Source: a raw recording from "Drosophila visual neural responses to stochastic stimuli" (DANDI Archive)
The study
The authors image neurons of the motion-detection circuit in the optic lobe of living fruit flies during visual stimulation. They alter ion channel expression in single cell types to ask how input timing relates to the speed tuning of the direction-selective T4 and T5 cells. Mi1 is an excitatory medulla input to T4.

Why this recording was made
It is one of many from control and manipulated flies, and was not chosen for what it shows. This female carries RNAi against the glutamate-gated chloride channel GluCl in Mi1. Mi1 expresses GCaMP6f (grey, brighter when calcium rises; 930 nm excitation). There is one panel. The excerpt covers raw frames 7241-8020 of 11576, averaged in fours: 195 frames, about 0.31 s apart, 0-59.69 s, assuming the stated 13 Hz (the series header says 3 Hz, taken to be an error). Averaging hides faster changes. The stimulus and its timing in this clip are not stored; stripes or uniform flicker are probably stray stimulus light. Frames appear already motion-corrected, so jumps or black margins may remain; bleaching is uncorrected. Contrast is fixed, with light smoothing. Scale and orientation are unknown.

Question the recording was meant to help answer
How does calcium in Mi1 neurons vary over time during visual stimulation when GluCl is targeted by RNAi, and how does this compare with control flies?

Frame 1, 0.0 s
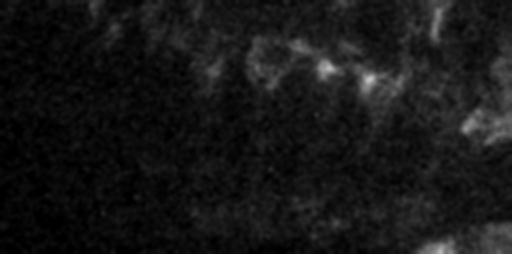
Mi1 is a columnar neuron of the fly medulla, with about one cell for each point in visual space. Its arbors lie mainly in layers M1, M5 and M9-M10, and in M10 its cholinergic terminals excite T4 dendrites. In other work, the lamina neuron L1 releases glutamate in the dark, which can hold Mi1 down through GluCl; brightening lowers glutamate, and Mi1 depolarizes and admits calcium. That synapse is not the only route: loss of GluCl across the whole brain abolishes Mi1 ON responses, but knocking it down in Mi1 alone left them close to control, so parallel inhibitory pathways can substitute (PMC6845231). Here RNAi targets GluCl in Mi1 itself, so a preserved light response would not be surprising. The strength of the knockdown cannot be judged from these images.

At this moment, Mi1 processes carry low, uneven GCaMP6f signal. Several brighter patches lie in a loose row, probably arbors of neighbouring columns sharing a layer, with a fainter band beyond a dark gap and a short straight neurite on the other side. The ring with a dark centre may be a loop of arbor or a cell body whose nucleus excludes the indicator. Brightness also depends on expression and on how much membrane lies in focus, so one frame cannot separate active from resting cells; it gives only a starting level.

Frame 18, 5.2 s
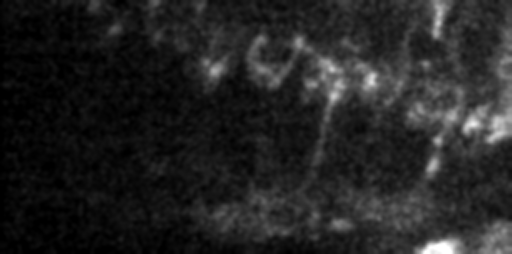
Mi1 neurons in many columns begin to admit calcium together between about 4.3 and 5.2 s. By 5.2 s the columns on the far side of the brightest arbor, two axons, the loop-shaped arbor and the band beyond the gap have all gained, and total signal is about half again what it was at 0 s. Rises in arbor, axon and far band at once suggest depolarization spreading through whole cells; the band is probably M9-M10, where Mi1 contacts T4, and the row possibly M5. A wide light increase would produce this, though the stimulus is unknown.

Before that, the columns do not rise in a clear order. The row and two axons are bright at 0.9 s, most arbors have faded by 1.8 s while one stays lit, and by 3.4 s that arbor and its axon have gained along with columns toward the dim end. Each Mi1 samples one point in space, so local light could do this, but total signal shows no sustained trend over these seconds and arbors come and go within a frame or two, which tissue moving through focus explains as well. Calcium rises thus occur despite GluCl RNAi, as expected if residual channel or parallel pathways suffice.

The earlier ring is now an open loop joined to its neighbour, so it is more likely arbor than cell body.

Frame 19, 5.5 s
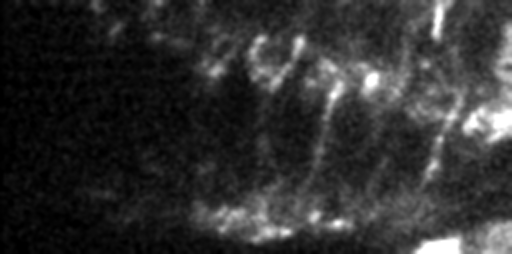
Mi1 calcium climbs steeply across the whole field within a third of a second. The presumed M9-M10 terminals roughly double, and the diffuse band of 5.2 s resolves into a chain of bright, bouton-like spots beneath the loop-shaped arbor and its neighbour. The loop, the columns at the bright end, a compact arbor core and both axons each gain about half in the same step, and a faint axon appears below the loop. The stretch of band toward the brightest columns had already risen by 5.2 s and now gains less, staying diffuse.

The terminals probably admit calcium through voltage-gated channels as the cells depolarize, which would favour acetylcholine release onto T4. Voltage should cross a cell this small in milliseconds. The terminals below the loop pass the middle of their rise about 0.1-0.3 s after the axons, less than or equal to one frame, so any delay is not resolved here and could only hint at local calcium entry and buffering.

Almost nothing dims as the axons sharpen, so a focus shift cannot be the main cause, although a few dim-end arbors barely gain. Without the stimulus timing, none of this can be assigned to GluCl loss.

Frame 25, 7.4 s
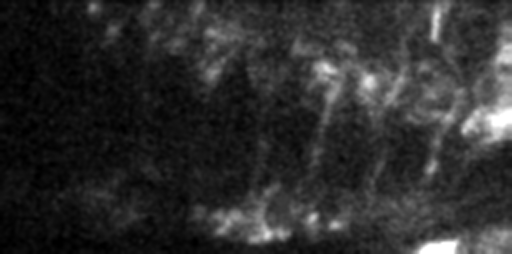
Mi1 calcium reaches its peak at about 5.8-6.5 s in nearly every column and process in view, then starts to fall. The presumed M9-M10 terminals reach roughly four to five times their starting brightness, with the loop, axons, bright-end columns and the straight neurite two to four times theirs, all within about half a second to a second of one another. By 7.4 s the terminals and the main axon have lost about a third to two fifths of that gain. A light-driven depolarization shared by many columns, followed by waning drive, would produce this smooth course.

The loop-shaped arbor falls faster. It is strong until 5.8 s, weakens at 6.2 s, recovers at 6.5 s and has lost most of its gain by 7.4 s, while the terminals beneath it remain lit. Calcium clearance in one column could contribute, but its outline breaks up as another axon grows clearer farther along the row, which fits movement along the optical axis. Movement thus adds to the loop's course.

It does not explain the shared rise, because structures at different depths and places gain together and the terminals change smoothly. The loop's loss cannot be read as a faster decay caused by GluCl RNAi.

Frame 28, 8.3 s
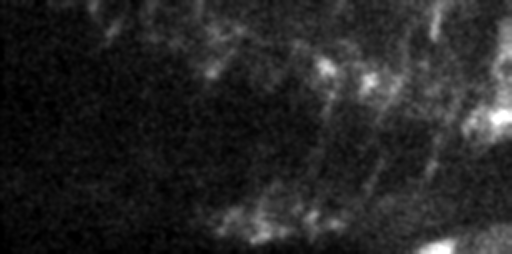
Mi1 calcium is probably falling across many columns, about a second after the high phase. Between 7.4 and 8.3 s the diffuse arbor around the two brightest columns thins, the M9-M10 terminals fade while keeping their layout, and the faint far band at the dim end of the row sinks almost to background. The brightest columns at the other end also lose signal. A loss shared by arbor and terminals whose outlines largely persist fits GCaMP6f decay as pumps and exchangers clear calcium, perhaps after light dims or as the cells adapt; bleaching should be slower.

The axons do not follow this smoothly: one weakens sharply at 8.0 s and partly returns, while its neighbour weakens at 7.7 s and reappears, so movement still contributes. Two compact arbor cores stay relatively bright, either from lasting calcium or dense indicator. The terminals now dim alongside the arbors, giving no support to slower terminal clearance. Without a control, this decay cannot be linked to GluCl RNAi.

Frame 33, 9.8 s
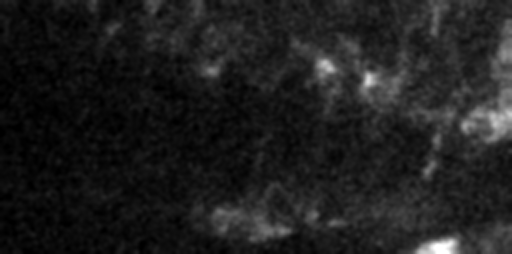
Mi1 calcium keeps falling, more slowly, with no new shared rise apart from a slight unevenness near 8.6-9.2 s. The M9-M10 terminals lose their brightest boutons gradually but at 9.8 s are still about twice their starting level, and the columns at the bright end of the row lose much of their strongest signal, though unevenly. Depolarizing drive that wanes over seconds, with pumps and exchangers removing calcium, fits this better than a sudden end of input, and would gradually reduce acetylcholine release onto T4. Two compact arbor cores lose only about a seventh of their signal, and one is already back near its level at 0 s, so dense indicator or a high resting level explains them better than a lingering response.

The loop-shaped arbor returns as a thin outline at 8.6 s and is lost again by 8.9 s without its neighbours following closely. A response in that column alone is possible, but movement through focus is likelier and supports that reading of its loss at 7.4 s. The axons wax and wane separately, and the straight neurite drops abruptly only at 9.8 s, so neither gives a reliable decay rate to relate to GluCl.

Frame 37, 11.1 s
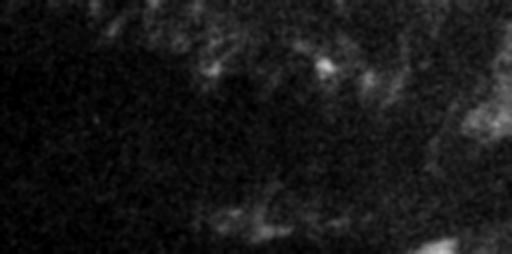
Mi1 calcium completes its return in the arbors here: by 11.1 s total signal is back to its level at 0 s, while the M9-M10 terminals remain about half again above theirs. The columns at the bright end hold until about 10.5 s; the ring-like arbor there even brightens slightly at 10.2 s, then loses signal at 10.8 s and is dim and diffuse by 11.1 s. The bright patch in the far band drops first, between 10.2 and 10.5 s. Weaker depolarizing drive with continued calcium extrusion would explain these losses. However, the ring's dark centre also fills in at 11.1 s, so defocus contributes.

The columns do not act as one. One compact core stays bright, while its neighbour drops sharply between 10.5 and 10.8 s, so the earlier reading that dense indicator or high resting calcium keeps both bright no longer suits the second. Arbors toward the dim end recover modestly at 11.1 s, either a small local calcium rise or tissue moving into focus. The M9-M10 terminals, briefly sharper at 10.5 s, show no matching rise, which favours movement. These mixed changes offer no clean measure of GluCl's effect.

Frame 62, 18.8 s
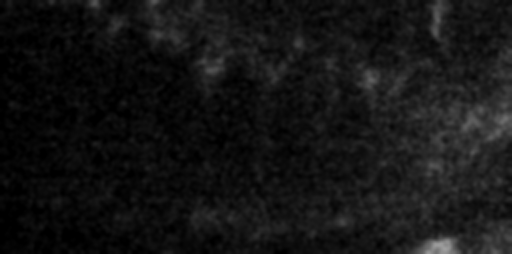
Mi1 calcium probably stays low over these eight seconds, as the M9-M10 terminals lose the last of their earlier gain: they lose contrast by 12.3 s and are almost gone from 16.3 s. At 14.8 s the compact core that had nearly vanished outshines its partner, and by 15.1 s an adjoining arbor and a descending axon also gain. Local brightening could depolarize these cells together, but the same axon and arbor reappear at 17.5 s with that core dark, and the terminals add almost nothing, so tissue moving through focus explains much of this.

From about 16.6-17.2 s a diffuse glow without outlines spreads through the gap between the bright-end columns and the band, and it persists to 18.8 s. It does not cover the whole field, so it is more likely out-of-focus fluorescence, from Mi1 columns above or below the plane that brightened or shifted, than stray stimulus light.

The long-bright core falls to near background by 18.8 s, so dense indicator alone no longer accounts for its persistence: its calcium fell or it left focus. The far-band patch persists. At 18.2-18.5 s the other core, the straight neurite and dim-end arbors flash while the long-bright core is dark, again favouring movement, so no decay rate here can be tied to GluCl.

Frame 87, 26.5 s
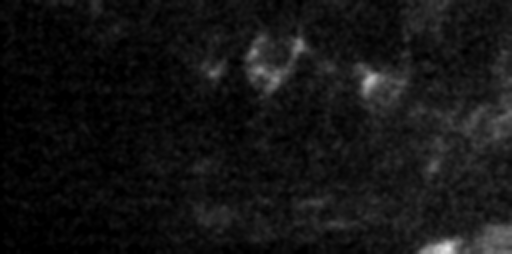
Brain movement probably carries different Mi1 arbors through focus here, with no sustained rise shared across the row. At 19.7-20.0 s one lower arbor and its axon stand out down to the M9-M10 band, which gains only weakly; by 20.3 s the core above that arbor, a second core and a compact arbor are bright too. The first core is strongest at 20.3-20.6 s, brightens again at 24.0-24.3 s, dims by 25.2 s along with most of the row, and has nearly vanished by 26.5 s. In the final third of a second the loop-shaped arbor, the second core and a second far-band patch appear together. Each Mi1 samples its own point in space, so local light could drive a switch between columns, but structures this far apart changing in one step favour a shift of the tissue.

The loop's return with its familiar shape shows that its earlier losses were reversible, so bleaching cannot explain them. The straight neurite returns at 22.8 s, then disappears by 26.5 s. The diffuse glow in the gap lasts until about 25.5 s, then weakens. The terminals show no matching strong rise, leaving output to T4, and any GluCl effect, unresolved.

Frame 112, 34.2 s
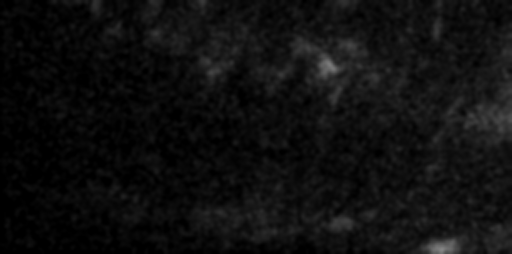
One Mi1 column is lit for about five seconds here, either because its cell held calcium or because its arbor stayed in focus. Its core is nearly dark at 26.5-27.4 s. Its lower arbor and axon appear first at 27.7-28.3 s, together with the straight neurite, and the core is bright from 28.6 s to 33.8 s, then loses almost a third of its signal in one step at 34.2 s. It is no brighter than it was at 0-3.4 s or near 20 s, which suits one steadily bright arbor passing in and out of focus.

The loop-shaped arbor offers a rough focus check: it has a similar outline at 26.5 and 31.7 s, yet the core is bright only at the later time. This favours a real calcium change in that cell, perhaps from local light, although tilt could move columns differently. The loop also dips at 31.4 s between two appearances and the straight neurite flashes again at 32.6-32.9 s, so movement continues. At 34.2 s the neighbouring arbors also dim with the core, fitting shared decline or defocus. The diffuse glow in the gap fades to its earlier low level by about 30 s.

The M9-M10 terminals never rise with the core, so neither stronger output to T4 nor an effect of GluCl RNAi can be inferred.

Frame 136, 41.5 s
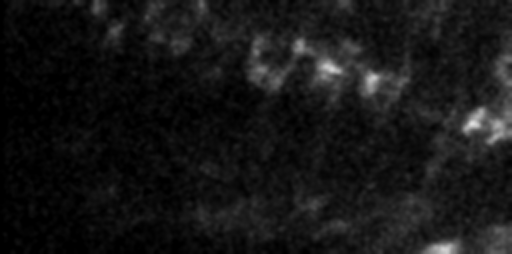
Brain movement probably returns several Mi1 columns to focus by 40.0-41.5 s, after a spell in which other parts of the cells were in view; a small shared calcium rise cannot be excluded. Both compact cores are bright at 34.8-35.1 s and dim to near background by 36.3-36.6 s. The second core flashes at 36.9 s, the loop-shaped arbor at 37.5 s, and by 37.8 s a long axon below the first core and the straight neurite beyond the row stand out while the arbors stay faint. By 40.0 s this reverses: the neurites fade, both cores are bright, and the columns at the bright end resolve from haze into sharp arbor. Shared depolarization should brighten arbor and axon together, so this exchange fits tissue moving along the optical axis.

The cores dip at 40.9 s and recover by 41.5 s, when the loop reappears. Both reach about the level they had at 34.8-35.1 s or a little above, so little new calcium is needed. The M9-M10 terminals gain only slightly. The far-band patch stays visible but is itself dimmest near 34-37 s and brightens by more than half by 38 s. Stronger output to T4 is therefore not shown, and nothing here can be timed for comparison with control flies.

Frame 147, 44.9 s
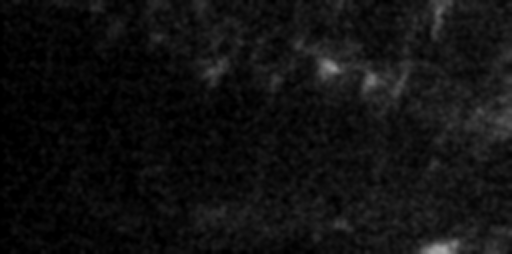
Tissue movement probably accounts for most of the change in the Mi1 columns here, although they could also be losing and regaining calcium at different rates. The loop-shaped arbor weakens first, by 42.2 s, while the columns at the bright end stay strong and a thin side branch and axon emerge beside them. By 42.8 s those columns have collapsed to haze and the second core is nearly dark, yet the first core persists at reduced strength. Calcium extrusion after drive ends could be this fast with GCaMP6f, but the loss of sharp outlines favours a focus shift.

Both cores recover by 44.0-44.3 s in their former shapes, and a compact arbor just beyond the missing loop brightens, then all three dim slightly. Local light changes could drive this recovery, or tilt could return only these columns to focus, since the bright end stays diffuse. The M9-M10 terminals stay near their floor while the cores halve and recover, so renewed output to T4 is not supported. The far-band patch endures, arguing against uniform signal loss; the mixed decay rates cannot be assigned to GluCl RNAi.

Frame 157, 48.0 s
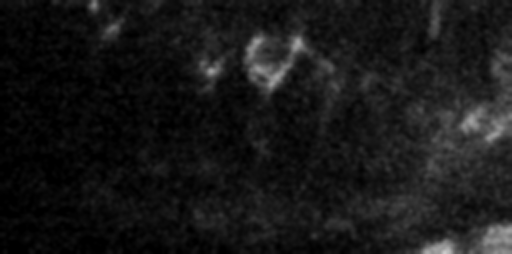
The diffuse glow between the bright-end columns and the M9-M10 band returns at about 45.8-46.2 s, doubling within two frames and persisting to 48.0 s, much like the one that began near 17 s. It has no outlines and the terminals do not gain, so it is probably out-of-focus light from Mi1 columns above or below the plane, either active or shifted.

One Mi1 column may admit calcium briefly at 46.8-47.4 s. Its core weakens by 46.2 s, then brightens to 47.1 s together with its lower arbor and descending axon. Unlike the opposite changes of arbor and axon at 37.8 s, this joint gain could be depolarization of one cell, perhaps by local light. The core only regains its usual level, however, and the newly resolved lower arbor could mean that more of the cell came into focus.

That core and axon fade from 47.7 s as the loop-shaped arbor appears, bright by 48.0 s. The columns at the bright end sharpen and a second far-band patch brightens with the loop, which favours a focus shift. Yet those columns were also sharp at 45.5 s without the loop, so added calcium in the loop, or tilt, remains possible. The fall is too confounded to reveal an effect of GluCl RNAi.

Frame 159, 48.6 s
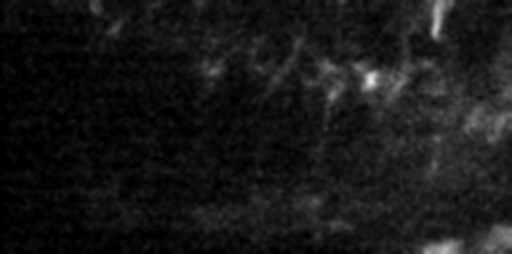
Brain movement probably brings two Mi1 columns back into view here, so their calcium need not have fallen much at 48.0 s. A compact core that was near background becomes the brightest spot in the row by 48.3 s and stays strong. The neighbouring column regains its upper arbor first, then its lower arbor and descending axon by 48.6 s. Meanwhile the loop-shaped arbor fades to a thin oblique strand, and the straight neurite beyond the row brightens. This exchange of structures fits a focal shift or tilt, and supports that reading of the 48.0 s swap.

Local light could still have depolarized the compact core's cell, since GCaMP6f can report a calcium rise this fast. The columns at the bright end stay sharp at 48.3 s as the core appears, then blur, so one uniform shift does not explain every change. The M9-M10 terminals gain only faint spots, so stronger output to T4 is not shown, nor can any rise or decay be tied to GluCl RNAi.

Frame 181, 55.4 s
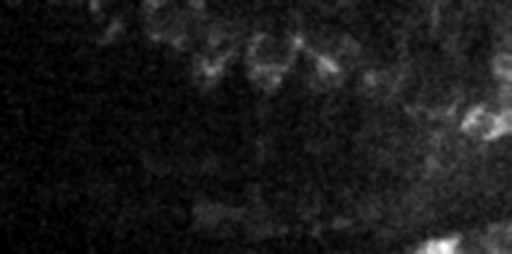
Two neighbouring Mi1 columns mostly brighten and dim together here, which points to a shared cause, before movement brings a different set of arbors into view. The compact core that was brightest at 48.6 s drops by more than half within half a second, then is bright again with its neighbour at 50.2 s. Both decline to a low at 52.9 s, the neighbour flashing at 53.5 s, and both are bright once more at 54.8 s. A light change reaching both columns could do this, but the straight neurite also stands out at 50.2 s and the M9-M10 terminals hardly change, so tissue moving through focus is at least as likely. No several-second calcium decay can be read from either core.

At 55.4 s the loop-shaped arbor returns in full and the bright-end columns resolve from haze into a ring, as the straight neurite fades. A weaker version of this combination appeared at 52.0 s, so a recurring tissue position explains it better than shared depolarization. The diffuse glow in the gap persists throughout. The terminals stay faint, giving no sign of stronger output to T4, and nothing here can be assigned to GluCl RNAi.

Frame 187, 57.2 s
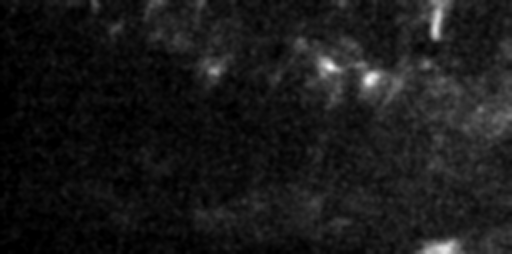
Several Mi1 columns may admit calcium together at 57.2 s, but brain movement is exchanging the arbors in view at the same time. The loop-shaped arbor fades by 56.0 s, the ring at the bright end dissolves into haze from 56.3 s, and the straight neurite beyond the row strengthens from 56.6 s, reversing the exchange at 55.4 s and fitting a tissue shift better than calcium clearance.

The compact core is bright at 56.0 s while the ring is sharp, near background by 56.6-56.9 s, then bright again at 57.2 s. Its jump within 0.3 s, alongside gains in its neighbour and an arbor beyond the missing loop, could be a shared response to light. Yet the straight neurite gains by more than half in that same step, and a similar pairing of core and neurite appeared at 48.6 and 50.2 s, so a recurring focal position is the simpler reading.

The M9-M10 terminals do not move with this jump, so neither stronger output to T4 nor a GluCl effect is shown.

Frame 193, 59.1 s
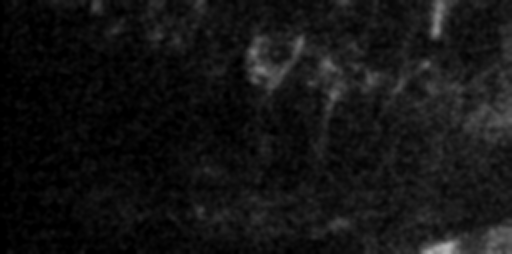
Brain movement probably carries different arbors through focus here, while one Mi1 column may hold raised calcium for over a second. The compact core's jump at 57.2 s has mostly gone by 57.5 s, as the straight neurite fades and the bright-end columns begin to sharpen, so that moment now looks more like passing tissue than a shared calcium rise. The neighbouring core stays bright through 58.8 s with its axon visible from 57.5 s, even as the bright-end columns peak at 57.8-58.2 s and blur again. Sustained depolarization could explain this, as could an arbor extending deeper along the optical axis. Over the same two seconds the diffuse glow in the gap fades, after some eleven seconds, so its source has dimmed or moved away.

At 59.1 s that core dims abruptly as the loop, an oblique strand and a second far-band patch appear together, favouring another shift. The loop returns with the bright end hazy and the neurite strong, so its pairing with the ring at 55.4 s was not one fixed tissue position; tilt or a separate calcium rise is needed. The M9-M10 terminals stay faint, leaving T4 output and any GluCl effect unresolved.

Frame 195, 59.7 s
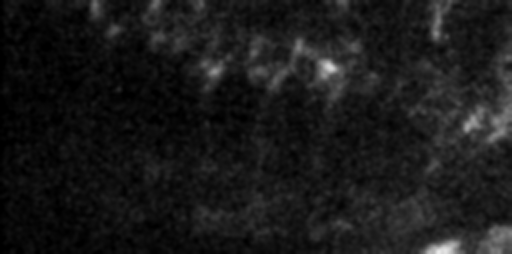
Brain movement probably accounts for most of this last exchange, although a few Mi1 columns may also admit calcium at 59.7 s. The loop-shaped arbor and its oblique strand sharpen at 59.4 s, then the loop breaks up by 59.7 s and the strand bends, with a thin bridge toward the neighbouring core. Calcium clearance could dim the loop but would not reshape the strand, so a different slice of arbor has come into focus. That core, dim at 59.1 s, brightens strongly while its axon does not, again unlike depolarization shared through one cell.

The arbor on the loop's other side rises over two steps, and columns toward the dim end gain as the bright end resolves from haze. A wider light response could contribute, but the M9-M10 terminals add only faint haze. The clip therefore shows one Mi1 calcium rise that is secure with GluCl RNAi, the shared one peaking near 6 s. With a single such event, no stimulus record and moving tissue afterwards, its timing and size cannot be compared with control flies.

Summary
Mi1 neurons carry ON signals, one cell per visual column, from upper medulla arbors to M9-M10 terminals that excite T4. In other work, falling L1 glutamate releases Mi1 from GluCl inhibition on brightening, but knocking GluCl down in Mi1 alone left ON responses close to control, because parallel pathways suffice (PMC6845231). Here Mi1 cells begin with low, uneven calcium. Between about 4.3 and 5.8 s calcium rises across the whole field, in arbors, axons and presumed M9-M10 terminals together, the terminals reaching roughly four to five times their starting brightness. It peaks at 5.8-6.5 s, falls halfway about two seconds later in the terminals, and total signal returns to its starting level by about 11 s, with the terminals trailing for a few seconds more. Shared depolarization followed by waning drive explains this; focus does not. Afterwards arbors and cores brighten and vanish, often within 0.3-0.6 s, while the terminals stay near their floor, so brain movement explains most of the later change. A diffuse glow between the bright-end columns and the terminals appears at 17-26 s and again at 46-58 s, probably from tissue out of the plane.

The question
The movie answers in part how Mi1 calcium varies, and not how it compares with control flies. With GluCl RNAi, Mi1 still shows one strong multi-column rise. Single columns may also rise alone, as at 28.6-33.8 s, but movement is a close rival. In one control recording of the same dataset, Mi1 columns and terminals rise together about every ten seconds; another fly with the same RNAi does so too, and a third less regularly. The absence of repeats here is therefore not a general effect of the RNAi, and may reflect a different stimulus, weak drive or the condition of this fly. Without stimulus timing, knockdown strength or several flies per group, the rise shows neither that GluCl loss alters the response nor that GluCl is dispensable.

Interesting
First, terminals follow the arbors closely during the early response but only weakly afterwards, whereas in the control recording they follow the arbors throughout. The later brightenings are then probably changes of focus rather than full responses of the cells; terminal calcium entry that needs stronger depolarization is the alternative. Confidence is moderate; fast volumetric imaging with a calcium-insensitive red marker would test it.

Second, the diffuse glow appears twice at the same place, begins within about a second, lasts roughly ten seconds, and leaves the terminals unchanged. It could be activity in Mi1 columns outside the plane, slow tilt, or stray light. I am confident that it happens, not why; a stimulus record and imaging at several depths would separate these.

Third, one far-band patch stays visible when nearly all arbors dim, as at 34.2 s, yet it is near its own minimum then and more than doubles with the shared rise near 6 s. It probably combines dense indicator or high resting calcium with a real response, but its identity is uncertain because it is cut by the edge of view; a structural stack and calcium lifetime imaging would help.

